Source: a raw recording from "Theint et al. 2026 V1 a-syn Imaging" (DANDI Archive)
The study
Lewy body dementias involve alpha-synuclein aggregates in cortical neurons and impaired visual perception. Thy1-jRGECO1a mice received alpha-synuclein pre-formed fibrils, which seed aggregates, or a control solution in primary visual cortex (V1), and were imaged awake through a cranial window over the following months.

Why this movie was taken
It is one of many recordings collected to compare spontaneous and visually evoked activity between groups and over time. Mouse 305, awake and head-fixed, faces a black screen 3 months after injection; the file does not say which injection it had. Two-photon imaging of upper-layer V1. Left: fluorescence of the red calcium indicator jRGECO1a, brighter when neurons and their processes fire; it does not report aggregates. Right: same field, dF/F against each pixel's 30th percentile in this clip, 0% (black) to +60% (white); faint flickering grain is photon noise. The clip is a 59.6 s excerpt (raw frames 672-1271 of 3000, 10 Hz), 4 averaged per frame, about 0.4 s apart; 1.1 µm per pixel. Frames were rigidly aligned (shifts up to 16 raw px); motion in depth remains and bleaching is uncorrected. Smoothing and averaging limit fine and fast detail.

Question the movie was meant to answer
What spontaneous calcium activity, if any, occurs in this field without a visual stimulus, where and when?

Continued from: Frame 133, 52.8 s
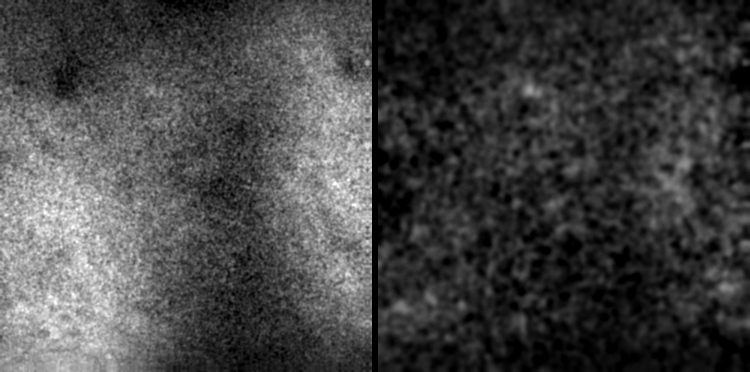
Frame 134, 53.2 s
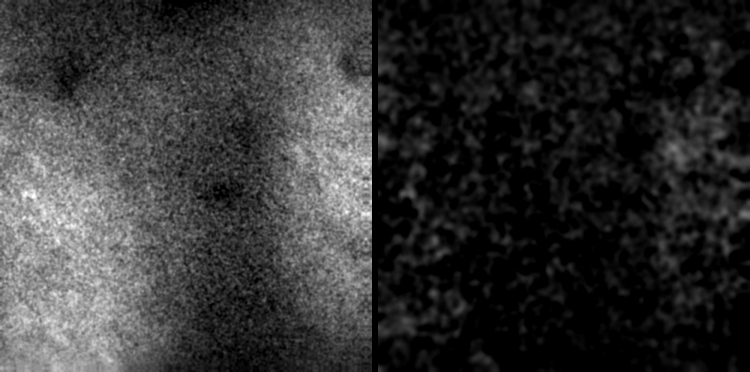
The diffuse neuropil lift collapses within 0.4 s everywhere except on the opposite side, where a patch beside the dim band stays raised while the dim band and upper field drop to or below baseline. Synaptic and dendritic calcium there may be clearing more slowly or being topped up by local input, which would make this the better candidate for real activity. The patch's brightest part has moved slightly, however, so it cannot be followed as one cell or process.

A dark profile in the dim band, probably a vessel or unlabelled cell, sharpens as the surrounding tissue dims, and fine points reappear at rest in the larger bright territory with only weak dF/F. Both suggest a new focal depth rather than new firing, so the speed of the fall is not a reliable measure of calcium clearance. The compact structure raised in the upper field at 52.8 s leaves only a trace, and no cell body clearly fires.

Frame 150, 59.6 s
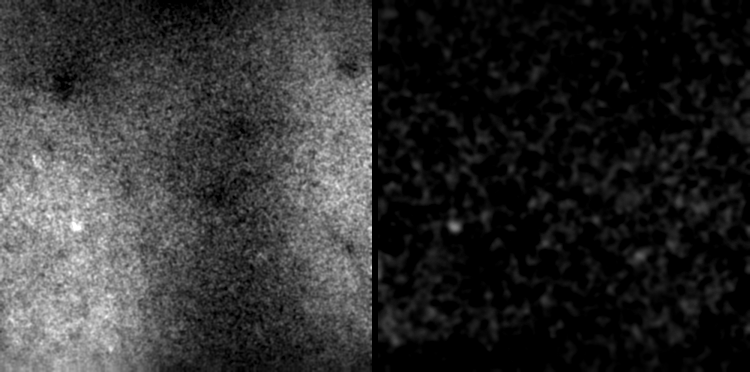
The excerpt ends with sparse firing in individual neurons and little sustained neuropil activity. At the upper far edge, the cell that was active for seconds around 19 s flares at 54.0 and 54.4 s. In the larger bright territory, one cell flares at 54.4 s and another at 55.2 s. Then the recurring cell near the dim band stays raised in most frames from 56.4 to 58.8 s. It glows at 56.4 s while the opposite side lies below baseline, so repeated spikes are probably topping up its calcium.

Its neighbour, the cell that fired with it at 48.4 s, joins it at 57.6 and 58.0 s, weakens at 58.4 s and glows alone at 59.6 s, when the recurring cell is lost. This repeats the order of 48.4 to 51.2 s, when both fired and then only the neighbour did. Partly shared input with separate bursts could produce this, but so could different depths passing through focus.

The opposite-side neuropil patch favoured at 53.2 s vanishes by 54.4 s along with a general fall, so movement weakens that case. A different patch lifts lower down at 55.2 s and is gone by 56.4 s. A far-edge structure there, raised at 57.6 and 58.4 s, is a modest transient candidate.

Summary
Upper-layer V1 remained active in front of a black screen, mostly through sparse, repeated firing of single neurons. The active structures are roughly 10 to 15 µm across and several lie on ring-shaped resting profiles, as expected for pyramidal cell bodies with the indicator kept out of the nucleus. When these neurons spike, calcium enters the soma and dendrites and jRGECO1a brightens. Weaker synaptic and dendritic calcium can raise the neuropil diffusely.

At 0.0 s most tissue was near baseline. Single cells flashed from 0.4 s, and several brightened together around 5.2 s. One cell near the dim band then dominated the clip: it was active from 10.0 to about 13.6 s, again at 17.2 to 18.4 s, 39.2 to 40.8 s, with interruptions from 43.2 to 48.8 s, and 56.4 to 58.8 s, roughly a quarter of the clip in all. A cell across the dim band joined its first two bouts, and a neighbour joined it at 48.4 and 57.6 s. The neuropil lifted broadly at 16.4 s and was falling by 17.2 s. Several cells glowed together around 21.6 and 41.6 s. Many others fired once or a few times on both sides.

Between events the tissue often dimmed as a whole while dark profiles blurred, and the fine texture drifted after about 28 s, so movement of the brain in depth probably shaped many weaker rises and falls.

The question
The movie answers this partly. Spontaneous calcium activity very probably occurs as brief or repeated local events in individual cell bodies, most often in the larger bright territory and less often on the opposite side. The best evidence is the recurring cell, which kept its contrast at 12.8 s while the whole field dimmed, and which was silent around 16 s and firing at 17.6 s. Cells that flashed twice in place, such as those at 0.8 and 3.2 s or 25.6 and 28.0 s, add support. Broad neuropil lifts at 16.4, 21.6 and 41.2 s may be shared activity, but focus changes probably contribute. Event counts, true durations and synchrony remain uncertain, and this single clip cannot show an effect of injection.

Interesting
1. One neuron fired in at least five bouts, the longest unbroken one lasting almost 4 s. In Thy1-jRGECO1a mice the somatic signal halves in under 0.2 s after firing (PMC6181368), and this cell also dropped steeply between 39.6 and 40.0 s, so repeated spiking is likelier than slow clearance. I am confident that it was active. Whether this is normal bursting or abnormal excitability is unknown; targeted electrical recording, with the injection known, could tell.

2. Neurons co-activated repeatedly and then diverged: the recurring cell with one about 280 µm away (10.0 and 17.6 s), and with a neighbour about 30 µm away that then fired alone (48.4 to 51.6 s and 57.6 to 59.6 s). Partly shared input could explain this. Confidence is low to moderate, because the repeats are few and depths may differ. Longer volumetric recordings would test whether the pairings exceed chance.

3. Neuropil lifts accompanied several active cells around 16.4, 21.6 and 41.2 s. Arousal or locomotion could recruit the network, or body movement could simply shift the brain. Confidence is low to moderate. Pupil and running records, alongside a calcium-insensitive reference fluorophore, would distinguish neural recruitment from motion.

